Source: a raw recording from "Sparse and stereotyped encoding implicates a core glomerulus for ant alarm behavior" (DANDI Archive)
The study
The authors image calcium in the antennal lobe, the brain's first smell centre, of living clonal raider ants (Ooceraea biroi), to ask how alarm pheromones are represented across glomeruli and how alike this is between individuals. Many ants were each given alarm pheromones, general odorants or paraffin oil.

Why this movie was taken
It is a negative control, paraffin oil alone, from an ant of the general odorant experiment (female worker, 60 days adult; clonal line B, ie1-DsRed, ObirOrco-QF2, 15xQUAS-GCaMP6s). GCaMP6s in olfactory sensory neuron axons brightens as calcium rises. Two-photon imaging, right lobe; up is lateral, right anterior, though the picture may be rotated or mirrored. Left panel: fluorescence, dim planes brightened. Right panel: rise over the first two volumes, black 0% or less to white +238%; falls are not shown, and movement or depth drift can cause speckle, patches or bright edges. Each frame is a maximum projection of 8 of 33 planes (35-140 µm deep, 15 µm apart), about 1.2 s apart, 0-47.18 s; oil given 2.3-7.3 s. Pixels 0.385 µm. Sideways movement was corrected per plane; depth drift and bleaching were not.

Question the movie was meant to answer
Does fluorescence in the antennal lobe change during or after paraffin oil alone, where and when, and could any change be movement rather than calcium?

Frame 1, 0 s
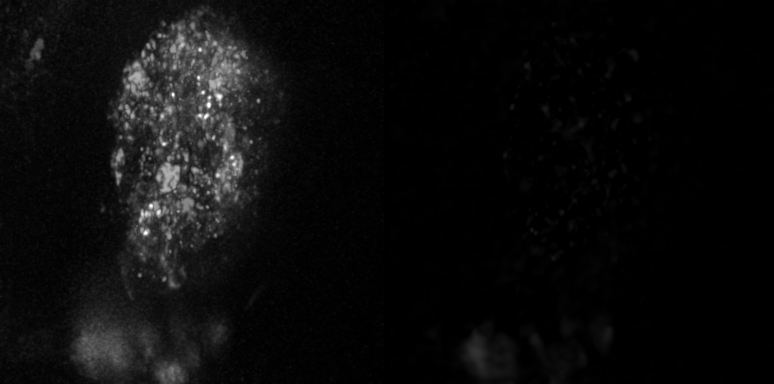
The antennal lobe is resting, about two seconds before the oil arrives. Olfactory sensory neurons in the antenna send axons here, and in insects generally, axons carrying the same odorant receptor converge on one glomerulus, where they synapse onto projection neurons and local interneurons. An odour that activates a receptor drives spikes, calcium enters the axon terminals, and GCaMP6s brightens in that glomerulus. Because Orco drives the sensor, the signal reports sensory input rather than the lobe's output. Clonal raider ants have roughly 500 glomeruli, so the lobe is crowded with small units.

Terminals show as a packed oval of patches and bright puncta; brightness reflects sensor amount and resting calcium together, so bright spots need not be active. Projecting distant planes also overlays glomeruli from different depths. The hazy patches beyond the medial end lack this texture and are probably tissue outside the glomeruli.

The rise panel is nearly dark, as expected because this volume helps set its own baseline. Faint flecks, and the stronger haze medially, probably reflect noise or slight movement between the first two volumes. Paraffin oil, the solvent, tests whether airflow, mechanical disturbance or solvent vapour alone excites these axons.

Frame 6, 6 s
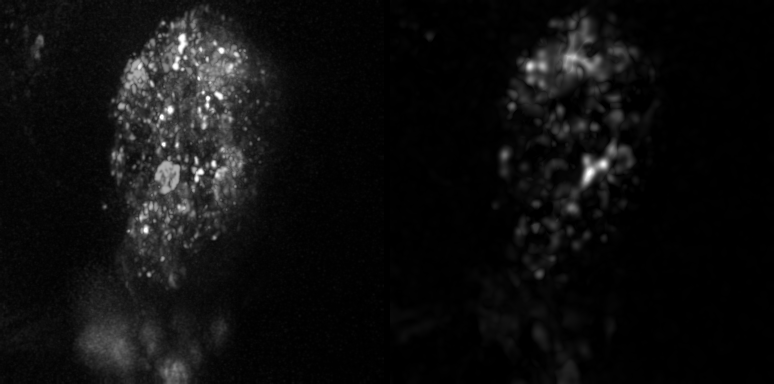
The lobe has most likely shifted in depth, carrying different axon terminals into the imaged planes, rather than responding to the oil. It had already moved once before the oil: at 1 s a small ring-shaped glomerulus came into view lateral to the central glomerulus, which narrowed, and both had mostly reversed by 2 s. Because that volume is part of the baseline, the rise panel barely shows it. Through the first two to three seconds of oil delivery the terminals stay near baseline, apart from a faint spot toward the anterior side. Slight changes appear at 5 s, then by 6 s fluorescence rises across the lobe, strongest laterally and in an anterior patch.

Calcium should brighten a glomerulus without redrawing it. Here the central glomerulus changes from a lobed patch to a rounded, divided profile, new puncta appear, and glomeruli at the anterior and posterior margins lose their earlier outlines. Simultaneous gains and losses fit new optical sections, which sideways correction cannot undo. Muscle contraction or a hemolymph pressure change in the living ant could probably push the brain this way. The valve switch might prompt it, although in a related setup the air flows constantly and is only diverted through the vial (PMC11265976).

Some real calcium entry could be hidden within this, particularly in the anterior patch, since GCaMP6s can rise this quickly.

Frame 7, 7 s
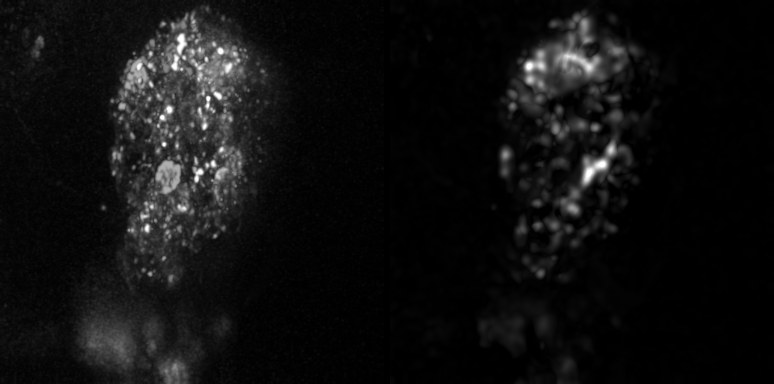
The lobe appears to be settling farther into its displaced position: most of the jump came by 6 s, and over this last second of oil delivery the same places brighten modestly rather than new glomeruli being recruited. The lateral rise fills into a broader patch with a curved band inside it, and the anterior streak lengthens slightly toward the medial side.

The central glomerulus shifts its internal divisions and outline again, yet the clearest rise beside it is a crescent along its lateral edge. The redrawing is the more telling sign. The weak rise in its body says less, because its brightest terminals already sit at the ceiling of the recorded brightness and could not show more calcium. The hazy tissue medial to the lobe also gains a little, which glomerular input would not readily explain.

The anterior streak stays ambiguous. Its steady position and growth during the oil could be calcium entry, but a maintained depth shift would look the same, and GCaMP6s is too slow for one second to separate them. Whether glomerular shapes and brightness recover together after the oil would help.

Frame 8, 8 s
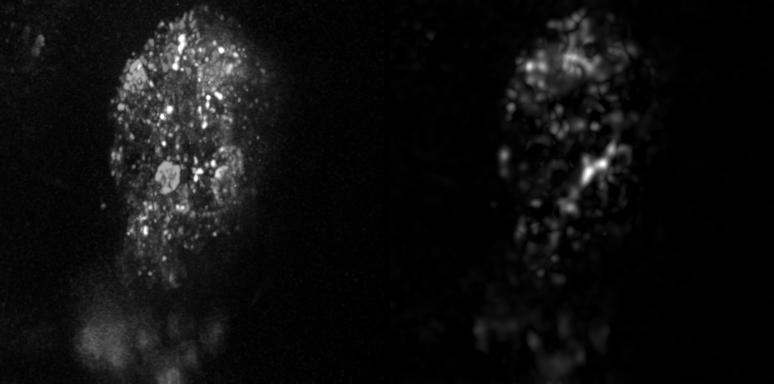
The lobe has probably slipped slightly back as oil delivery ends, at about 7.3 s, to roughly where it was at 6 s. The lateral rise dims by more than a quarter, close to its 6 s strength, while keeping its curved band and cluster of spots, and the divisions inside the central glomerulus also move back toward their 6 s form. Shape and brightness reversing together is what a small return in depth predicts. The step is small: the central glomerulus stays rounded, and glomeruli at the anterior and posterior-lateral margins largely keep their displaced outlines. Fading calcium could produce a dimming of this size within one volume, so the change of shape is the better evidence.

The anterior streak barely fades, so not everything recovers together, although its brightest puncta exceed the range of the rise panel and could hide some dimming. It runs along puncta beside the anterior glomerulus, which itself brightens mainly at its rim. Local calcium entry during the oil remains possible.

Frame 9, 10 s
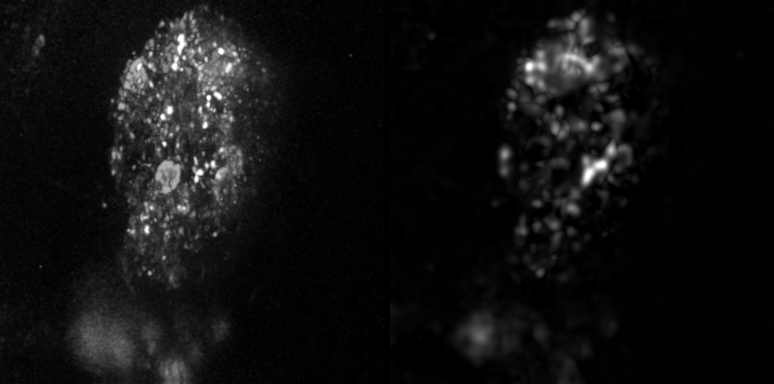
The lobe has probably slipped back farther into its displaced position, about two seconds after the oil ended, so the small return at 8 s lasted only one volume. The lateral rise strengthens to nearly its 7 s level and again fills into a broad patch around the same curved band, the posterior-margin spot extends, and the central glomerulus recovers the divisions it had at 7 s. Repeated waxing and waning in the same places, together with shape, fits a brain moving back and forth in depth, perhaps with muscle contractions or hemolymph pumping.

Outside the glomeruli, the hazy medial tissue is also redrawn, with its scattered weak patches giving way to one broad patch on its posterior side, which sensory axon input would not readily explain. The central glomerulus still shows little rise beyond a faint lateral crescent.

The core of the anterior streak brightens slightly while its medial extension does not lengthen. Lingering or offset-driven calcium entry cannot be excluded there, but its rise alongside these other changes favours movement.

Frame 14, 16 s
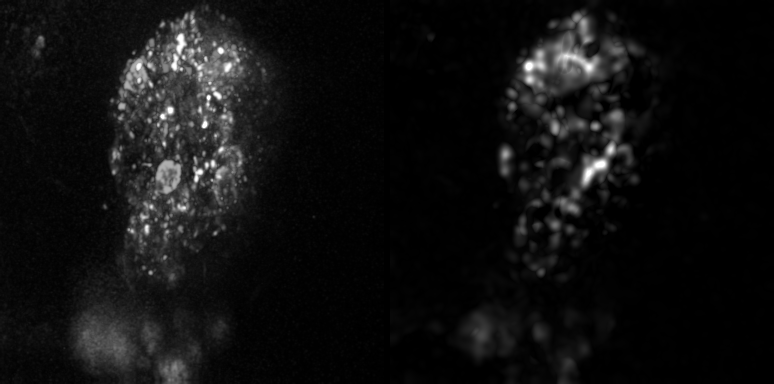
The lobe has probably come to rest at its displaced depth, because nearly nine seconds after the oil ended the axon terminals show almost the same pattern of rise as at 10 s. The lateral patch with its curved band, the posterior-margin spot and the anterior streak all persist at similar or slightly greater strength. A brief calcium transient reported by GCaMP6s should have faded by now, but persistence alone does not exclude calcium: in this ant's ethylpyrazine recording, a strong rise in one glomerulus outlasts the odour by tens of seconds. The better evidence is shape. The central glomerulus keeps its redrawn, rounded profile, and the marginal glomeruli keep their displaced outlines, as a depth shift that has not reversed would leave them.

The streak's medial end brightens for one volume at 11 s and falls back, so it is not a spreading response. The haze medial to the lobe comes and goes from volume to volume while the lobe stays steady, so its redrawing at 10 s was weak evidence for the lobe's own movement.

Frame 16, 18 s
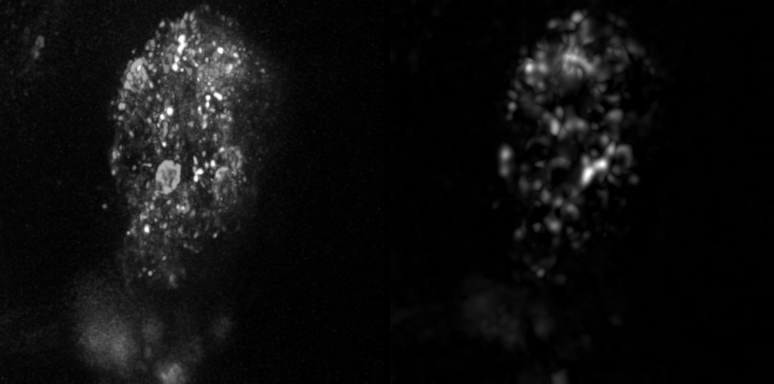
The lobe has probably slipped slightly back toward its starting depth, so the rest inferred at 16 s was only a hold of several seconds. The axon terminals keep the displaced pattern at 17 s, then within one volume the lateral patch dims by about a quarter around its curved band, one mid-lobe spot drops out, and the medial puncta weaken. A fall of this size is within reach of GCaMP6s, so speed does not separate calcium from movement. The same places weakened in the same way at 8 s, and many parts of the lobe changing at once fits a small common displacement more simply than many axons stopping together.

The step covers little of the distance back. The central glomerulus keeps its rounded, divided profile, with only its internal divisions shifting, and the posterior-lateral glomerulus loses some of its bright spots without regaining its original outline.

The posterior-margin spot and the core of the anterior streak persist. The streak weakens only slightly, mainly at its medial end, so sustained calcium there remains possible, though residual displacement is likelier.

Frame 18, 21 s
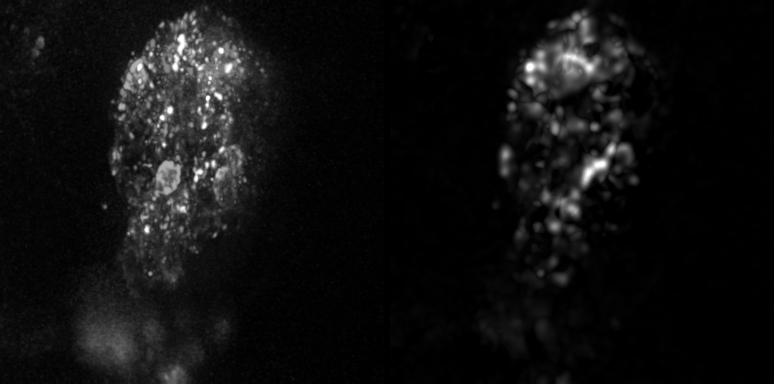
The lobe has probably slipped back to its fully displaced depth, about 13 seconds after the oil ended, so the small return at 18 s held for only about one more volume. The axon terminals barely change at 19 s. By 21 s the lateral rise has again filled into a broad patch around its curved band, the medial puncta have strengthened, and the bright spots inside the posterior-lateral glomerulus have returned. The central glomerulus stays rounded and divided throughout, so this step, like the one at 18 s, is small beside the jump at 6 s. The return of the same pattern in the same places fits a revisited optical section, although renewed calcium entry in the same axons could also brighten it.

This recurrence, long after the oil, suggests the ant's own movements are sufficient, though it does not rule out the stimulus as the trigger for the first shift.

The anterior streak keeps its bright core and joins a neighbouring lateral spot. Its persistence through both states leaves sustained calcium possible there.

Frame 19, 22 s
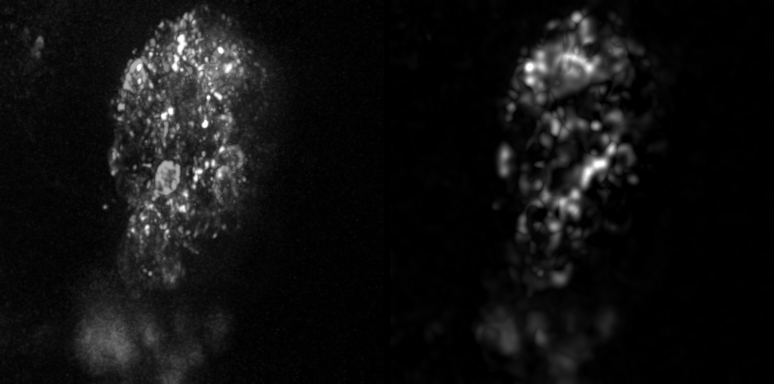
The lobe has probably slipped farther in the same direction or tilted, mostly at its medial end, about 15 seconds after the oil ended. Glomeruli there come into view as rounded outlines where loose puncta dominated at 21 s, and their rise takes the form of thin curved rims around dark centres. The rims alone do not decide the cause. A border moving into the imaged section would produce them, but in honeybees stained receptor axons branch mainly in the outer region of a glomerulus (PMC4148592), so calcium entry could draw a rim too. The new outlines are the better sign of movement. The anterior glomerulus also changes, its bright body giving way to a patchier, ring-like profile, and some mid-lobe puncta dim.

The lateral patch with its curved band, the posterior-margin spot and the core of the anterior streak barely change. The shift is therefore probably uneven along the lobe, although the streak's steadiness while nearby terminals are redrawn leaves local sustained calcium possible. The medial haze brightens as well, but it has flickered before and adds little.

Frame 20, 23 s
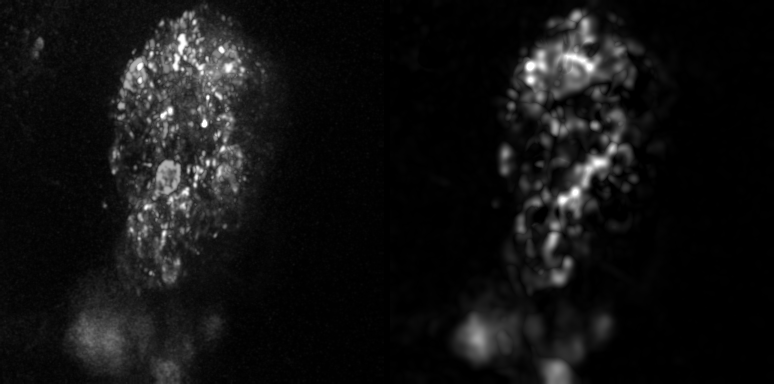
The lobe is probably at its farthest displacement so far, about 16 seconds after the oil ended, with its medial end still shifting or tilting most. Glomeruli at the medial end are redrawn again: some outlines seen at 22 s break up, and a small glomerulus at the tip gains a clearer, narrower border. The new rise there is a curved band and hook around a dark centre, appearing as those borders come into view. The lateral half keeps its glomerular shapes, although its patch brightens by about 15%. The anterior glomerulus regains a fuller body after its ring-like profile, as another change of section would allow.

The anterior streak's medial end brightens and joins its core into a nearly continuous chain, while the core itself barely changes. Calcium entry into a few axon terminals could do this, but the streak grows toward the region being redrawn, so movement is likelier. The tissue medial to the lobe brightens and rearranges too, though its habitual flicker makes that weak support.

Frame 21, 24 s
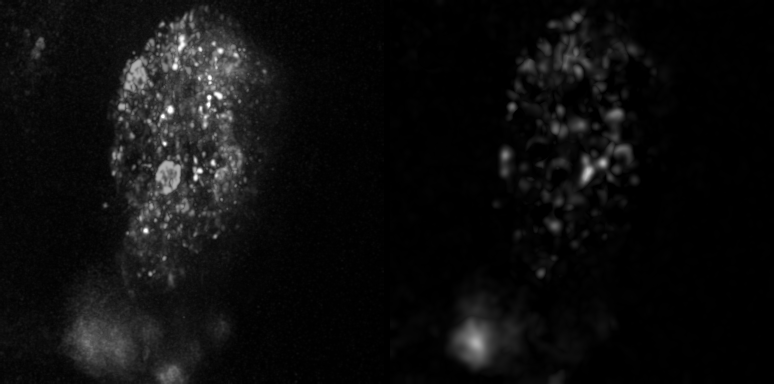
The lobe has probably jumped partway back toward its starting depth, about 17 seconds after the oil ended, to roughly the position it passed at 6 s. Within one volume the broad lateral patch and its curved band shrink to faint flecks, with about a third of their rise left, and the rims at the medial end vanish as the glomeruli there give way to scattered puncta. GCaMP6s can lose this much in about a second after a brief transient, so the speed alone is not decisive, but shape changes in the same step: the posterior-lateral glomerulus regains a fuller, clearly bordered body, and the central one rearranges its divisions. The central glomerulus nevertheless stays rounded rather than lobed, so the return is larger than the one at 18 s but well short of complete.

The anterior streak loses its medial chain and keeps only a short core, so most of its extension was probably displacement. That core and the dimmer posterior-margin spot fit the remaining offset, though local calcium cannot be excluded. The posterior medial haze stays bright, so it does not track the lobe's movement.

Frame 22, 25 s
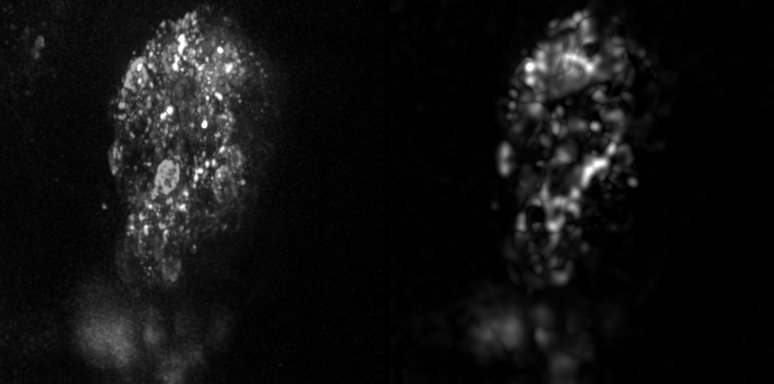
The lobe has probably swung back to its displaced depth, about 18 seconds after the oil ended, so the partial return at 24 s lasted only about one volume. The lateral patch refills around the same curved band, and at the medial end glomerular outlines reappear, including the small one at the tip, with the rise again forming rims around dark centres. GCaMP6s could brighten this fast, but renewed calcium entry would not readily restore both the earlier pattern and the glomerular outlines.

The posterior-lateral glomerulus narrows and gains bright spots in the same step, while the central one keeps its rounded outline but is redrawn inside, with small dark gaps replacing its branching divisions. A change of section would do this more readily than calcium.

The anterior streak rebuilds its chain as the rest of the lobe shifts, strengthening the case that its extension is displacement; its core also brightens, so some local calcium remains possible. The posterior medial haze keeps about the same strength but breaks into several patches, again out of step with the lobe.

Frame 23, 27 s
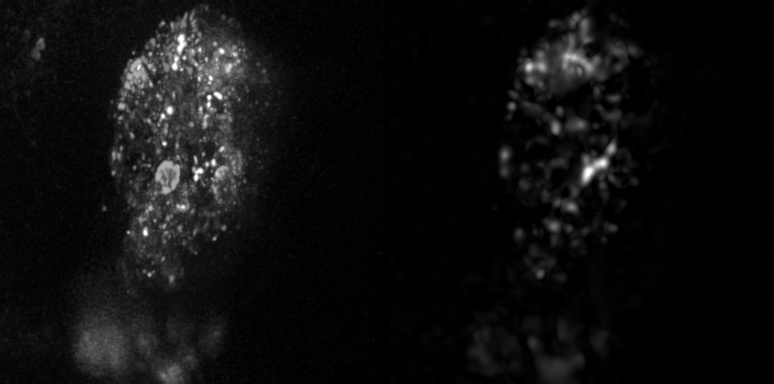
The lobe has probably slipped partway back toward its starting depth, about 19 seconds after the oil ended, with the medial end returning most. There the glomerular outlines, including the small one at the tip, give way to loose puncta, and their rims and the streak's medial chain break into separate spots. The lateral patch only dims, by about a third, keeping its curved band, unlike its near-collapse at 24 s. The central glomerulus stays rounded, but branching divisions replace the small dark gaps it showed at 25 s, and the posterior-lateral glomerulus regains a fuller body. This resembles the small returns at 8 and 18 s, so the brain probably passes through recurring intermediate positions.

The core of the anterior streak stays bright, dimming only slightly as most other terminals lose more. It could hold local calcium, but it also survived the 18 s return and shrank at 24 s, so terminals lying in the section at intermediate depths are likelier.

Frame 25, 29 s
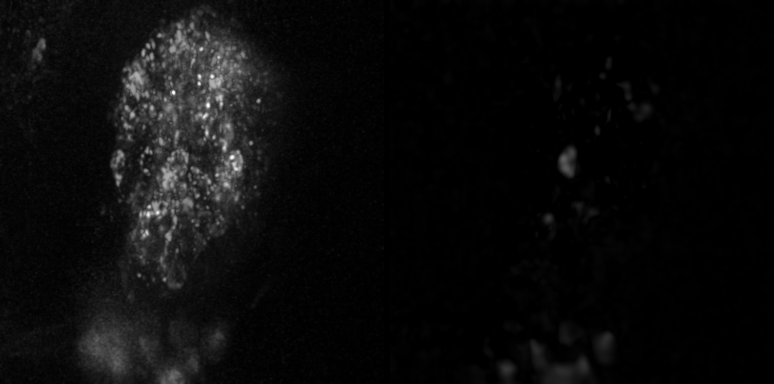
The lobe has probably jumped back through its starting depth, about 21 seconds after the oil ended, and come to rest slightly beyond it. The axon terminals hold the 27 s pattern through 28 s, then within one volume nearly every rise vanishes, including the lateral patch, the posterior-margin spot and the core of the anterior streak. Even GCaMP6s decay after single spikes, with a time constant near 0.7 s in mouse sensory neurons (PMC5898788), would leave more behind. The glomeruli at the anterior and posterior margins regain in the same step the outlines they lost at 6 s. The central glomerulus narrows, and a small ring-shaped glomerulus appears lateral to it, as they did for one volume at 1 s, before the oil. The streak's core was therefore most likely displacement too.

One clear rise remains, an oval about 8 µm long beside the central glomerulus, where the ring-shaped glomerulus has come into view, along with a fainter spot medially. A filled body could be calcium entry, but it appears as its surroundings are redrawn, and an overshoot past the baseline depth would also expose brighter terminals there. If it fades while its outline holds, calcium would gain support. The medial haze stays patchy, again out of step with the lobe.

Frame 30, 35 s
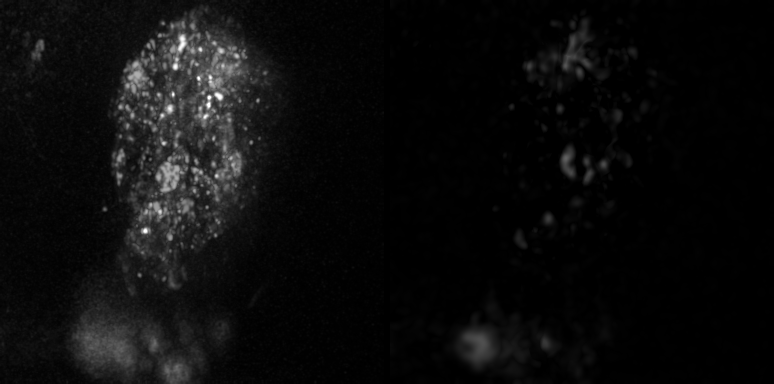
The lobe has probably eased back to its starting depth by 31 s and begun to leave it toward the displaced side by 35 s, 24 to 28 seconds after the oil ended. The axon terminals keep the 29 s pattern through 30 s. At 31 s the ring-shaped glomerulus breaks up and the central one broadens into the lobed form it had at the start, as a weak lateral rise returns. That rise roughly halves at 33 s and rebuilds by 35 s, each time in a similar branched form, and stays at about a quarter of its earlier displaced strength. Glomerular outlines change too: the rounded one at the medial tip loosens at 31 s, and the anterior glomerulus loses some of its clear border by 35 s.

The oval rise beside the central glomerulus weakens by about a quarter from 30 to 35 s and hollows into a crescent. Slow fading could be calcium, but its outline does not hold as the central glomerulus beside it is redrawn, which favours a changed section.

Between the central and anterior glomeruli, the rise appears only as separate spots. The posterior medial haze brightens and dims with the lateral rise here, unlike before, weakly suggesting movement shared with tissue outside the glomeruli.

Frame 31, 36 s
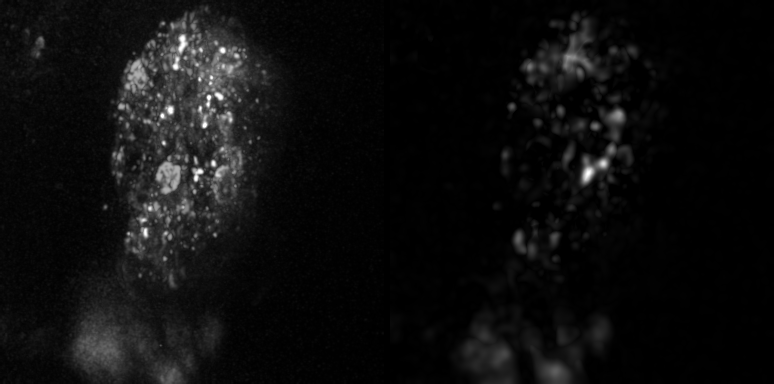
The lobe has probably moved most of the way back toward its displaced depth, about 29 seconds after the oil ended, without yet reaching it. In one volume the axon terminals regain the outline of the earlier displaced pattern: the lateral rise doubles and widens around its curved band but reaches only about half its former strength, the posterior-margin spot returns faintly, and the anterior streak's bright core reappears where separate puncta lay at 35 s. The central glomerulus changes with them, from a loose, patchy profile to a rounded, divided one with little rise in its body, and the anterior glomerulus becomes ring-like.

The streak's core is now the strongest rise in the lobe, so calcium entry there is possible. However, it vanished at 29 s and returns with the redrawn glomeruli, which favours bright terminals re-entering the section. The crescent beside the central glomerulus shrinks to a sliver without a stable outline, so its fading does not support calcium.

The medial haze also rearranges, brightening on its anterior side, but its habitual flicker makes this weak evidence.

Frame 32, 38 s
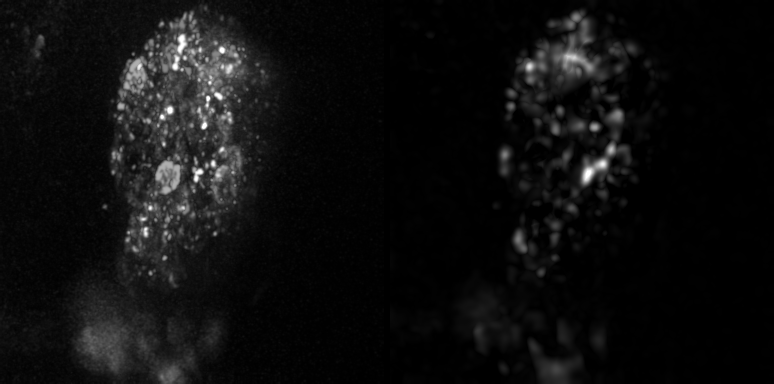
The lobe has probably kept moving into its displaced depth, about 30 seconds after the oil ended, in a step only a little smaller than the last. Axon terminals brighten where they did in earlier displaced states: the lateral patch gains about half again and fills out around its curved band, the posterior-margin spot nearly triples, and spots strengthen near the posterior-lateral glomerulus. That glomerulus narrows in the same step, and the central one changes its internal divisions while its body still shows little rise. The crescent on its lateral side shortens, and the spot lateral to the anterior streak dims slightly, so gains and losses are again mixed, as a changed section predicts.

The streak's core and neighbouring spots merge into a more continuous chain. Calcium could add to this, but the chain strengthens along with the wider displaced pattern. The posterior medial haze dims as the lobe's rise grows, so the two are out of step again.

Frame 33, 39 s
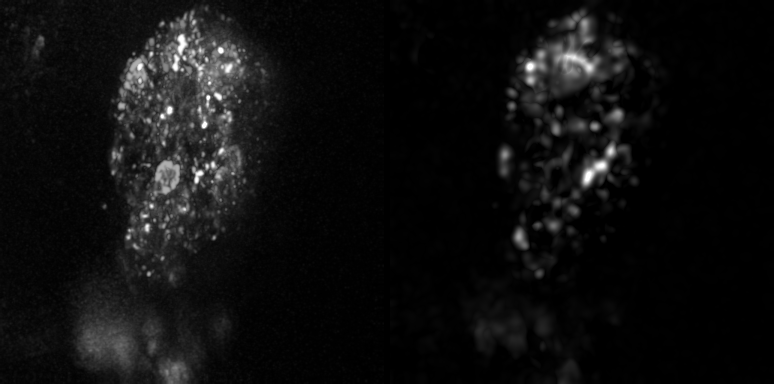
The lobe has probably slipped slightly farther into its displaced depth, about 32 seconds after the oil ended, in a smaller step than those at 36 and 38 s. Axon terminals brighten mostly where they had already risen: the lateral patch strengthens and fills beneath its curved band, and paired spots beside the posterior-lateral glomerulus intensify. Filling could reflect calcium entry, but that glomerulus also narrows and becomes spottier, which calcium alone would not do.

The central glomerulus opens a darker middle within its rounded profile, while the faint rise along its lateral border becomes a longer arch. A displaced edge would do this, although axons branching near the glomerulus surface could also draw an arch if calcium entered them.

The anterior streak remains the strongest rise. Its middle spots brighten slightly without the chain lengthening, so weak local calcium remains possible. The medial haze now strengthens posteriorly and fades anteriorly, but that rearrangement is within its usual flicker.

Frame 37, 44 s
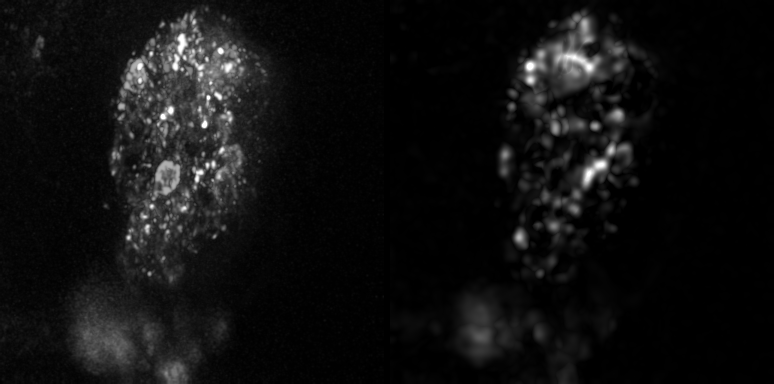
The lobe has probably settled at its displaced depth, holding there from 32 to 37 seconds after the oil ended, so the slow slip of 38 to 39 s has nearly stopped. The axon terminals keep the same pattern volume after volume: the lateral patch with its curved band, the posterior-margin spot and the anterior streak all persist. Only small puncta in the middle and medial lobe shift slightly, and the central glomerulus keeps its rounded profile with almost no rise in its body.

The streak's core neither spreads nor clearly decays over about five seconds, which argues against a brief GCaMP6s transient. Sustained calcium could also look this steady, but the streak's earlier loss and return with glomerular shape still favours displacement. This stability also shows that the earlier one-volume jumps were not ordinary flicker.

The posterior medial haze brightens at 44 s while the lobe stays still, so it again changes independently of the glomeruli.

